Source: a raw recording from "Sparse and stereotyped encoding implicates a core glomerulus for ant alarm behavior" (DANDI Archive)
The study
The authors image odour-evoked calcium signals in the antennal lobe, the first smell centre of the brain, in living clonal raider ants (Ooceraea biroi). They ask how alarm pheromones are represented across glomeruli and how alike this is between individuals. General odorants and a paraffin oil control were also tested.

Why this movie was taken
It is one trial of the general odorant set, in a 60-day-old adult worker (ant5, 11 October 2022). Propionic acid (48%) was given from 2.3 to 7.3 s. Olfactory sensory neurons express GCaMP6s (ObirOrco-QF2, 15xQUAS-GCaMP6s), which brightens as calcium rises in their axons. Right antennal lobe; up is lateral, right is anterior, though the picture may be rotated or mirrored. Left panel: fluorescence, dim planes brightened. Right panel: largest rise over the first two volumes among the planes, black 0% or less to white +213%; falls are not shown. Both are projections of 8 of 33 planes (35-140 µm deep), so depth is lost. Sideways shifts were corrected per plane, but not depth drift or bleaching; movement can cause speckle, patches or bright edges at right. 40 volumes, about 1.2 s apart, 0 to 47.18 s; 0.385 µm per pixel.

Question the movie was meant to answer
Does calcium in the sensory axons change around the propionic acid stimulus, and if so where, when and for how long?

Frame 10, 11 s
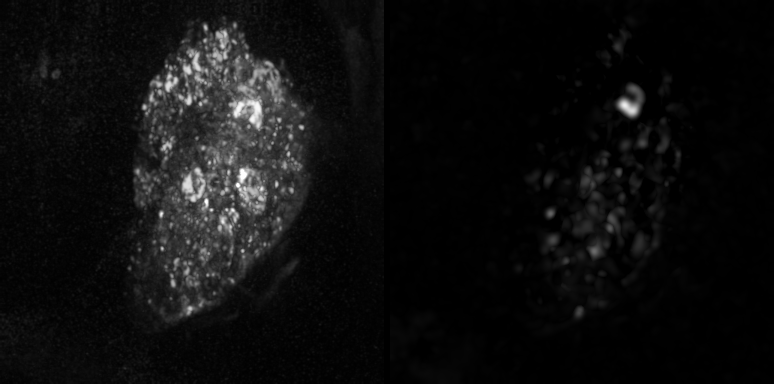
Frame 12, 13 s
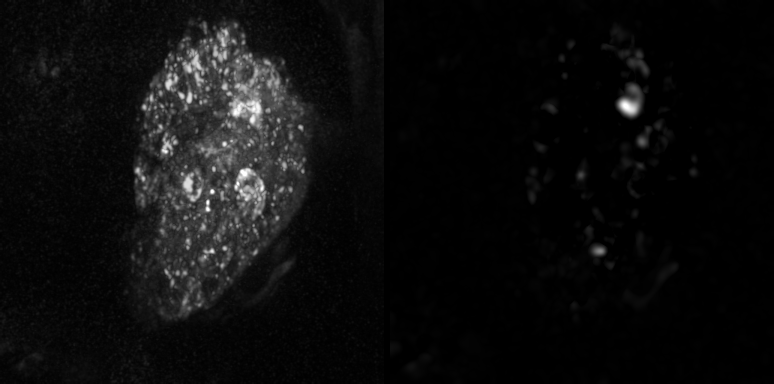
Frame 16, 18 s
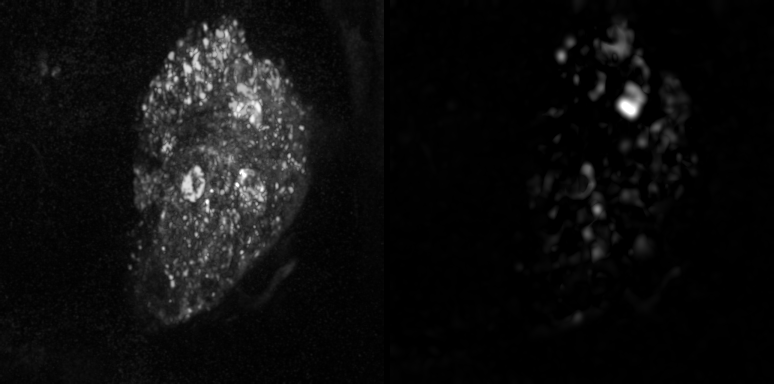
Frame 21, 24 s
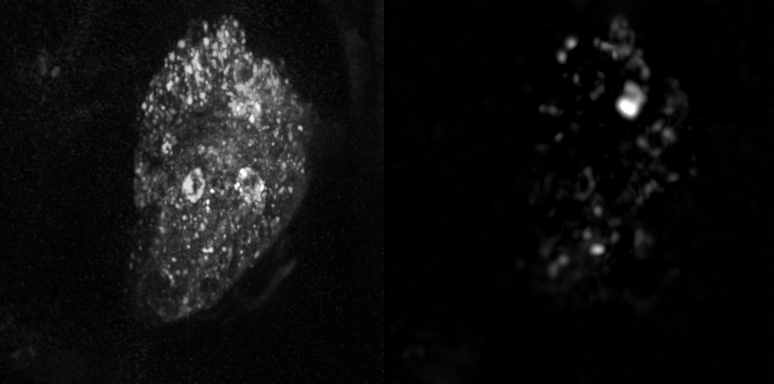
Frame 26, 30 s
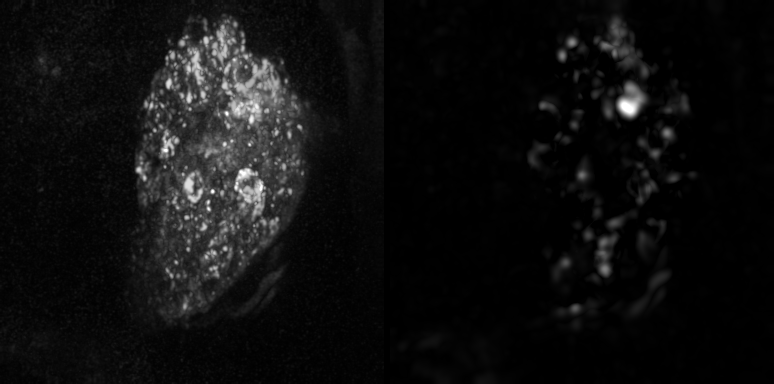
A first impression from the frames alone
One sparse, very long calcium-like gain outlasts the acid by about 20 s. The gain appears between 6 and 7 s, near the end of the odour. It climbs smoothly while the rest of the lobe is nearly still, grows to about 18 s and holds to about 28 s. Slow GCaMP6s decay alone should give a fall after 7.3 s, not more growth. Continued firing, acid lingering on the antenna, acidification of the sensillum lymph, or slow calcium clearance could sustain it (inference). A slow depth drift is the main rival.

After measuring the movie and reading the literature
One ant smell-centre spot stays bright after acid
In both acid trials of one ant, the same spot in the smell centre began to brighten around the end of a 5-second puff, grew for about ten more seconds and was still roughly half as bright 40 seconds later; this is probably real activity, but tissue moving in depth has not been ruled out.

Two tests would settle this finding, alignment of all 33 planes in depth and an oil trial with similar drift, and neither could be run. What follows rests on one ant, with the same site seen in 2 of 2 trials with 48% propionic acid.

The site is a two-lobed patch beside and within a horseshoe-shaped lateral glomerulus. In the main movie it starts at about 6 s, is at about 97% by 7 s, grows to about 18 s, holds to about 28 s and keeps about 100% gain at 47 s. The core is clipped, but an unclipped flank shows the same growth and ends at half its peak. The repeat trial has the same shape and a trace correlating at 0.90. With ethanol the site shows no persistent gain, though that trial did not drift in the same way. Two other ants given the acid could not be judged.

The display could have produced part of this. The right panel takes the largest gain over 8 planes 15 um apart and hides falls, so a bright glomerulus sliding into a dim plane would look like a gain. Several measurements fit that. The brightness panel does not rise at the spot and the horseshoe dims. Lobe brightness mirrors the spot in both trials. In the main movie a slow change of texture elsewhere follows the spot at r=0.94, beyond all 2000 surrogates, and after frame 28 the spot follows texture frame by frame. In the repeat a texture jump falls on the first step.

Other measurements do not fit it. In the main movie frames 1 and 8 have nearly the same lobe texture (0.88) but the spot differs 1 to 101. In the repeat frames 6 and 14 match at 0.84 but the spot differs 36 to 160. The slow texture link is absent there (p=0.41), and no other site follows the spot closely. I put a real response at 60-65% and depth drift at about 30%; how long it lasts is less certain than that it occurs.

Growth after 7.3 s is ordinary: the same group takes frames 9-14, about 10-16 s, as the response peak. The nearest paper opened, PMC11265976, reports that propionic acid excites glomerulus G4 in ants of this age, possibly this site. Fly sensory axons also show prolonged responses. At most the length in this one ant is new. The cause, whether lingering vapour, continued firing, slow clearance or acidification, was not tested.

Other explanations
1. Depth drift moving the horseshoe into a formerly dim plane: about 30%. For: all items under 'against' above, including r=0.94 beyond surrogates in the main movie. Against: 18 to 117 at frames 6-9 with unchanged lobe texture; growth at matched texture in both trials; a texture model fitted on frames 13-40 predicts 61-107 at frames 1-6, where 0-18 is seen. A local depth shift of this glomerulus alone is not excluded.
2. Slow delivery, lingering vapour or slow wash-out: compatible with a real response and about as likely as continued firing as its cause. For: the laboratory uses frames 1-5 as baseline, 'before calcium responses were typically detected', and frames 9-14 as peak. Untested: no vapour measurement.
3. Display clipping as the whole cause: excluded, since the unclipped flank grows. It flattens the core.
4. Acidification of sensillum lymph or a pH effect on the sensor: under 10%, untested.
5. Spontaneous event: under 5%, since it recurs at the same latency in 2 of 2 trials.

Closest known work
Nearest opened: PMC11265976: same species, sensor, acid, concentration and age class; propionic acid excites G4, with peak window frames 9-14 and area summed over frames 6-40. Left as new at most: in 1 ant, 2 of 2 trials, one site at about half height at 47 s.
PMC5960692 (opened): fly sensory axons with on, off and prolonged responses to odours including dilute propanoic acid; in most glomeruli positive responses return to baseline within 20 s, and the acid lowers some. Differs in species, dose and duration.
PMC13733831 (opened, abstract only): spontaneous calcium events in pupal clonal raider ants; not odour-evoked.
PMC2841603 (search result only, not opened): odour imaging in Camponotus ants.

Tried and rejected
Clipping as the whole cause: rejected. Lobe-wide movement as the cause of the onset in the main movie: not supported; in the repeat a texture jump coincides with the first step, so only the later growth is cleared there. Ethanol as a drift-matched control: rejected, its texture never moves along the main axis (projection -2 to 6 against -38 to 28). The cross-trial axis test is itself limited, because textures of different trials match only at about 0.5-0.67. Texture alignment of the two acid trials leaves their peaks 6-7 px (about 2.5 um) apart, and the fixed main position in the repeat gives only up to 99, so each trial's own peak was used. Other acid-treated ants as replicates: undecidable. First registration attempt failed with a software error and was redone. Plane-by-plane correction is impossible from these files.

